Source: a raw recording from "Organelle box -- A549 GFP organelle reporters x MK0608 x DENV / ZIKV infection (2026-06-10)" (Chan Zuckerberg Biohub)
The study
Live A549 human lung adenocarcinoma cells carrying one GFP organelle marker and one mCherry virus reporter are imaged with or without dengue or Zika virus, and with MK-0608 (an inhibitor of viral genome replication) or its solvent DMSO.

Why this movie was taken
It is one of 16 fields of the dengue plus MK-0608 (30 µM) condition; companion movies show dengue with DMSO and uninfected cells with either treatment. It was not chosen for its content and may be uneventful. Top left: GFP-TOMM20 (mitochondrial outer membrane). Top right: label-free phase, one plane. Bottom left: mCherry pAL40, a dengue infection sensor; from general knowledge, not the record, such sensors sit in the endoplasmic reticulum and move to the nucleus when cut by the viral protease. Bottom right: merge, GFP green, mCherry magenta. Four frames, at 0, 6, 12 and 18 h after the first; filming began a few hours after virus was added; dose not given. 0.352 µm per pixel. GFP is a maximum projection that may miss part of the cell depth. Gamma 0.7, fixed contrast, bright parts can saturate; no bleaching, drift or focus correction. Cells may move, divide or detach unseen between frames.

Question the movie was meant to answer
With virus and MK-0608 both present, do the sensor's location and brightness, the mitochondria or the cells change over 18 h, and if so in which cells and when?

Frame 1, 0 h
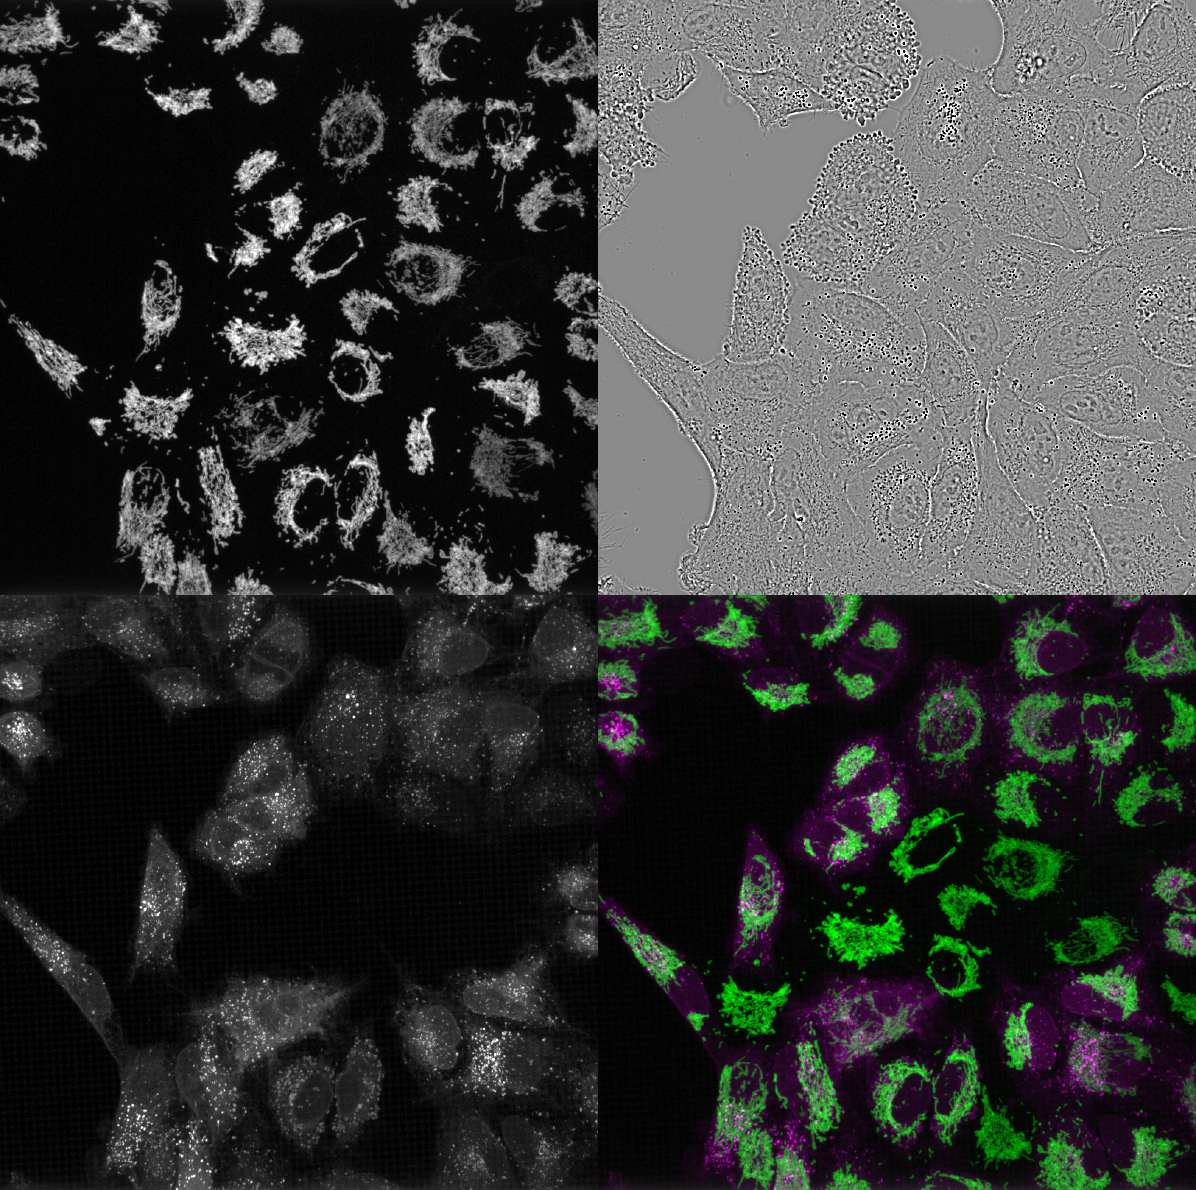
These A549 cells form an epithelial sheet bordering open substrate, and the experiment asks whether dengue can establish itself in them when its genome copying is blocked. Dengue RNA is normally translated at the ER, where the NS2B-NS3 protease cuts the viral polyprotein and NS5 copies the genome. MK-0608, a nucleoside analogue, acts as its triphosphate against the viral RNA polymerase (PMC4862633), so incoming genomes could still be translated but little protease should accumulate. The pAL40 sensor should then stay largely uncut and outside the nucleus.

At this first time point, a few hours after virus addition, there is no clear sign of established infection. Sensor expression is uneven: several mid-field cells have bright TOMM20 but almost no mCherry, so they cannot report infection. Expressing cells carry cytoplasmic puncta, perhaps sensor in lysosomes or aggregates, over a diffuse pool. Some nuclei, including that of the thin elongated cell at the gap, hold faint diffuse signal no brighter than their cytoplasm. Uninfected cells, with MK-0608 or DMSO, show the same puncta and faint nuclear signal at this time, so both are the sensor's baseline and not evidence of cleavage.

Mitochondria form dense, mostly tubular networks beside or around nuclei, with a few scattered fragments. Most cells are flat and attached, though clusters bordering the gap are thick and granular, possibly stressed. One adjoining pair, with mitochondria at opposite ends, may be recent daughters.

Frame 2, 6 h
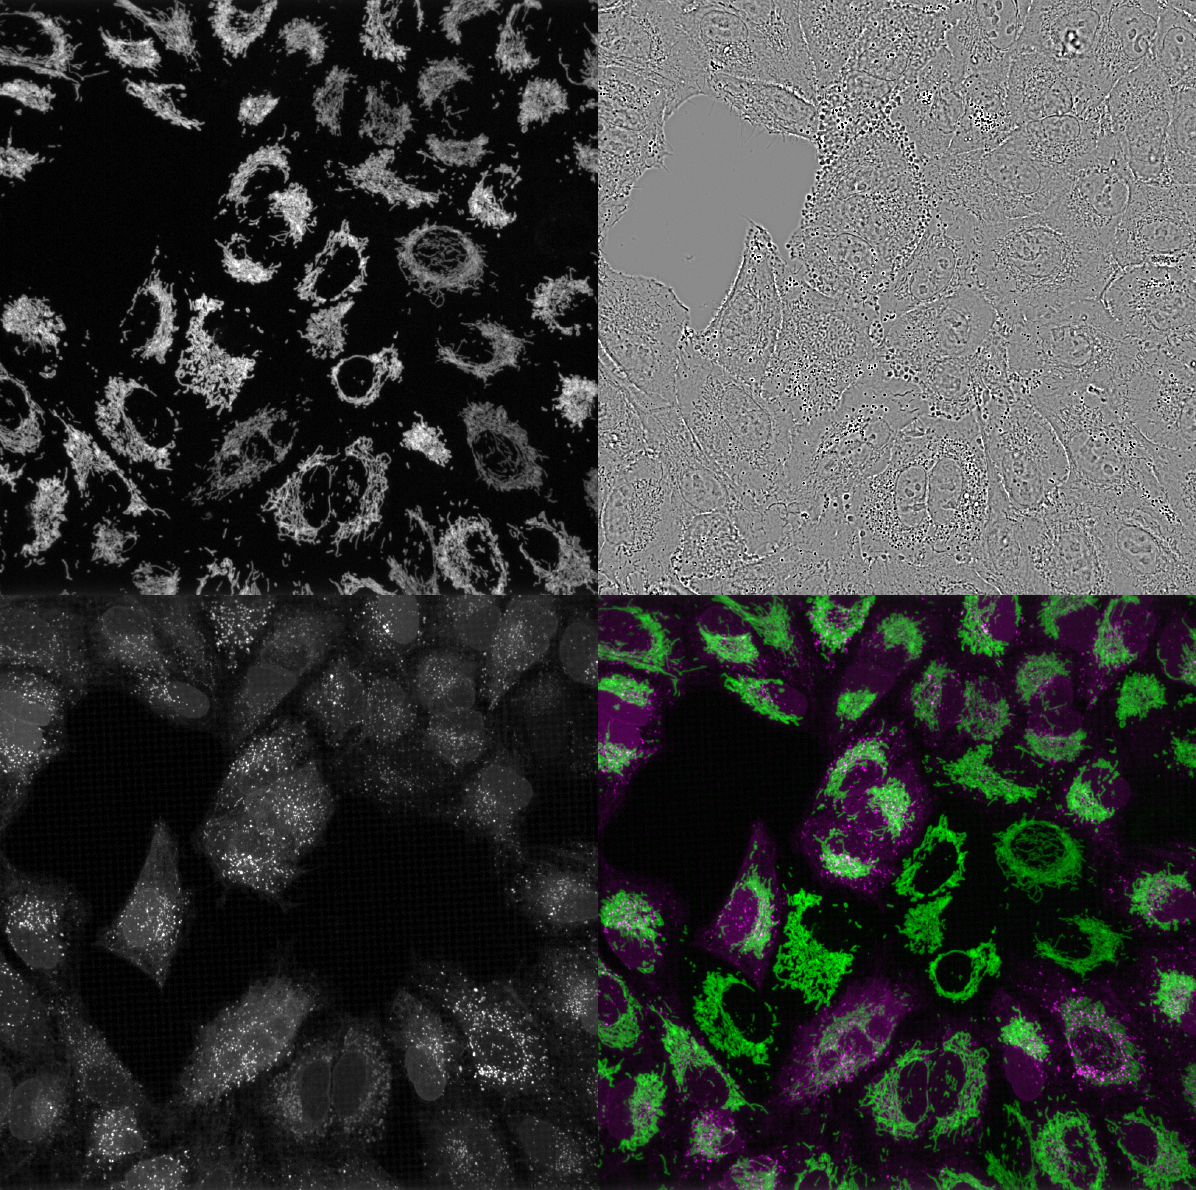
The first nuclei have begun to take up pAL40 sensor, while the sheet spreads and closes its gap. The spindle-shaped cell at the gap, whose nucleus did not stand out before, now has one that is smoothly filled and clearly brighter than its cytoplasm. An adjoining pair at the upper left border has flattened, yet its nuclei are brighter and now exceed the surrounding cytoplasm. Flattening alone should have dimmed them, so early cleavage by dengue protease is the likely reading in these few cells. Uninfected cells show no comparable shift, whereas dengue-infected cells given only DMSO already have many bright nuclei at this time, so MK-0608 is probably holding protease down.

Elsewhere the puncta remain cytoplasmic and any nuclear fill is faint, within the baseline seen without virus. The lower side-by-side pair of nuclei stays darker than its cytoplasm. The thin elongated edge cell is no longer recognisable, so its nucleus cannot be followed.

Border cells have advanced, cutting the visible bare substrate from about 6,100 to 2,600 µm². The thick clusters at the gap have broadened though they remain granular, so spreading is a better reading of them than stress. The TOMM20 networks have opened into looser, still tubular arrays, probably because cells are flatter; there is no general fragmentation or collapse.

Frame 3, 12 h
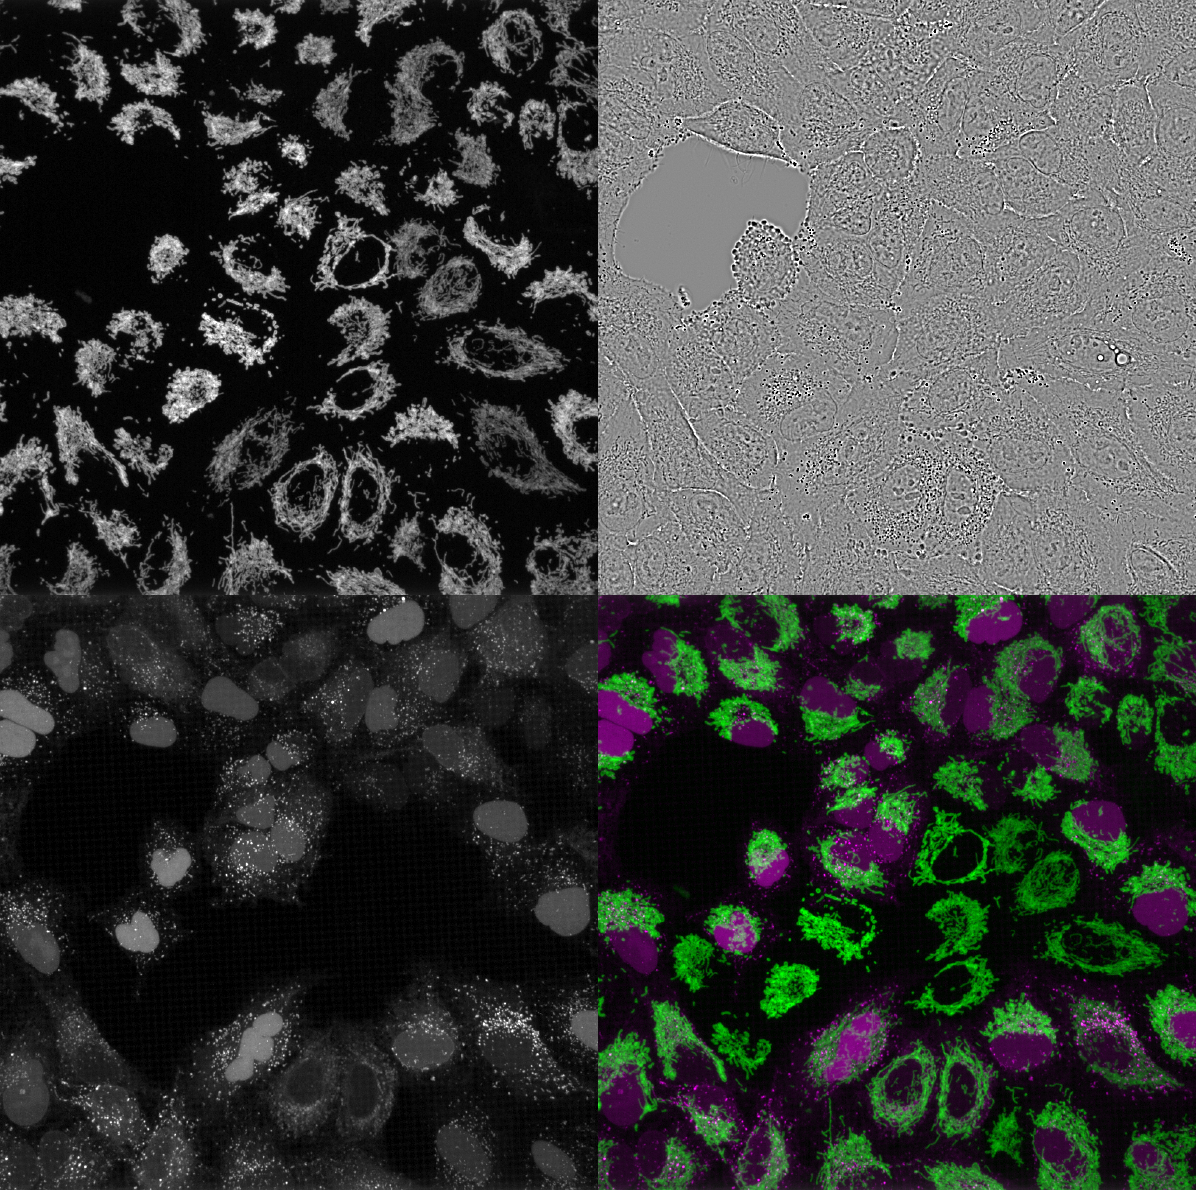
Many cells have now moved pAL40 signal from the cytoplasm into the nucleus, the change expected if dengue protease cuts the sensor. The clearest same-cell case is the elongated cell beside the lower side-by-side pair: its multi-part nucleus, dim at 6 h, is about 2.6 times brighter and far exceeds a cytoplasm that has dimmed. The upper left pair has nearly doubled its nuclear signal without dividing. Where the spindle-shaped cell stood at the gap there are two compact cells with equally bright nuclei, probably its daughters. The lower side-by-side pair still has dark nuclei, and a cell rich in puncta nearby shows no nuclear rise, so the switch is not universal.

Uninfected cells given MK-0608 keep the sensor outside their nuclei at this time, so neither the drug nor the sensor alone explains the shift; it depends on virus. Infected cells given DMSO are further ahead, with most nuclei already bright, so MK-0608 appears to delay protease build-up rather than prevent it. Protease translated from incoming genomes and residual genome copying both remain possible.

Most TOMM20 networks stay tubular, including in switched cells. One cell near the gap has beaded mitochondria but almost no sensor, so its infection status is unknown. The gap keeps shrinking; one of the two probable daughters there is still granular and compact.

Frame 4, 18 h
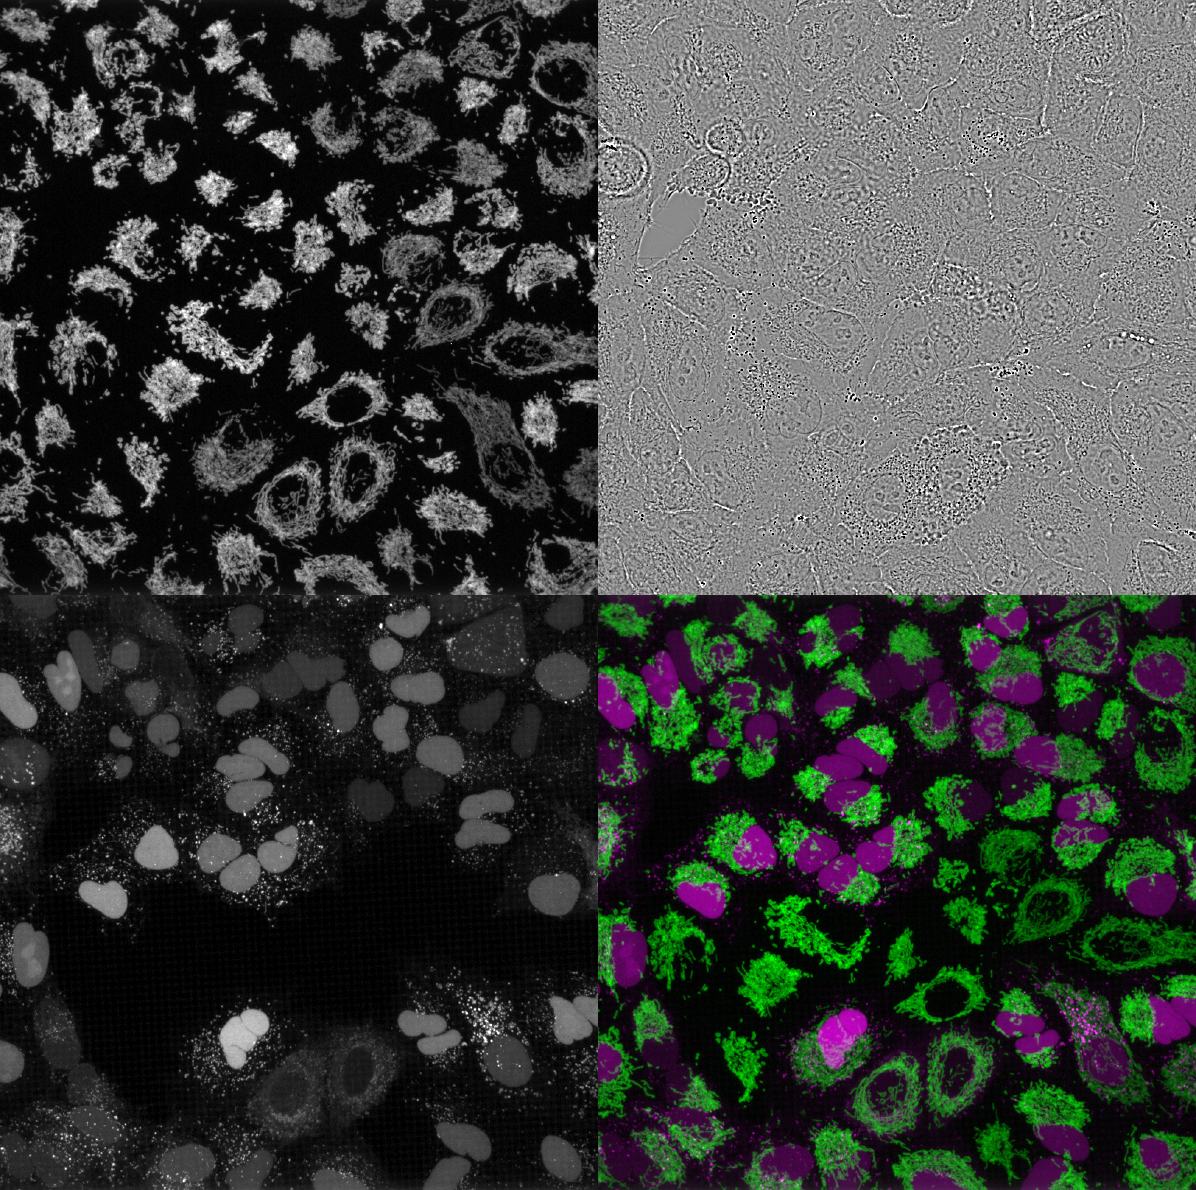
The nuclear shift of pAL40 has become the rule among expressing cells, with nuclei now standing out sharply from dim cytoplasm. The lobed-nucleus cell beside the lower pair is about 1.7 times brighter than at 12 h, and the puncta-rich cell to the right has doubled its nuclear signal while staying a single cell, so it switched late and without dividing. The lower pair itself still excludes sensor from its nuclei. Uninfected cells given MK-0608 show no such shift after the same 18 h, so progressive cleavage by dengue protease is the best reading. Infected cells given DMSO had largely switched 6 h earlier, so the drug seems to have slowed the protease without stopping it.

Cells evidently still proliferate: paired nuclei, some flanked by separate TOMM20 clumps, lie where single nuclei lay, suggesting divisions between frames. Cells also divide in the uninfected wells without sending sensor into their nuclei, so division does not explain the shift. A rounded cell beside the nearly closed gap has signal throughout, perhaps in mitosis. The compact border cell and its probable sister have respread, so neither was dying.

Many mitochondrial networks are more compact and one-sided, including in sensor-poor cells. Uninfected cells become similarly packed, so crowding explains this better than infection.

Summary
Dengue protease, translated from incoming RNA or made as genomes replicate, is thought to cut the pAL40 sensor from the ER and free it to enter the nucleus. MK-0608 should limit protease by blocking genome copying.

At 0 h, expressing A549 cells held cytoplasmic sensor as puncta and a diffuse pool, with faint nuclear signal like that of uninfected cells. By 6 h a few nuclei, at the gap and upper left, exceeded their cytoplasm. By 12 h many did, and by 18 h most expressing cells. A similar reporter in U2OS cells began entering nuclei about 8 h after dengue infection (PMC9640912).

Meanwhile the sheet kept growing: cells spread, nearly closed the gap (bare area about 6,100 to 160 µm²) and became more numerous and crowded, probably by division as well as migration. TOMM20 networks stayed largely tubular, opening at 6 h and often becoming compact and one-sided by 18 h. No widespread death or detachment was seen.

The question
Largely answered for the sensor. It moves into nuclei, first in a few border cells by 6 h, then widely by 12 and 18 h. The lobed-nucleus cell switches between 6 and 12 h and brightens further; the puncta-rich cell at lower right fills its nucleus only between 12 and 18 h. The lower side-by-side pair keeps dark nuclei throughout, and sensor-poor mid-field cells cannot report. Uninfected fields with either treatment show no such shift, so it depends on virus. Two dengue plus DMSO fields switch about 6 h sooner than this field and a sister field, so MK-0608 appears to delay but not prevent protease activity. These are few fields, one well per condition, and the sensor cannot separate translation of incoming genomes from residual copying. Mitochondria show no change tied to nuclear entry: their continuity stays level and uninfected cells pack similarly. Dengue protease is known to cut mitofusins in A549 cells (PMC4696832), but no general fragmentation appears here.

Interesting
1. The neighbouring lower pair keeps dark nuclei and sensor in a perinuclear, ER-like pattern. They may be uninfected or lack protease. A dengue plus DMSO field also holds a cluster that never switches, so MK-0608 is not needed for this. Waiting for mitosis is unlikely: uninfected cells divide without the shift, and several cells here switch undivided. Test with viral antigen staining and a cleavage-resistant sensor.

2. Puncta persist after the diffuse cytoplasmic signal fades, and uninfected cells have them too, so the virus does not make them. They may be aggregates or lysosomes, where some red fluorescent proteins accumulate after cleavage from their partner (PMC10085801), holding sensor the protease cannot reach. Persistence is fairly certain, identity a guess. Test with LAMP1 or ER co-labelling.

3. Some nuclei are lobed or clustered as unequal bodies, including the brightest one, whose cell already seems to have several nuclear bodies at 0 h. Lobed nuclei also occur with dengue plus DMSO and in uninfected cells, so neither drug nor virus is required; ordinary A549 variability or faulty division could explain them. Test with DNA and lamin staining, counting across all four conditions.

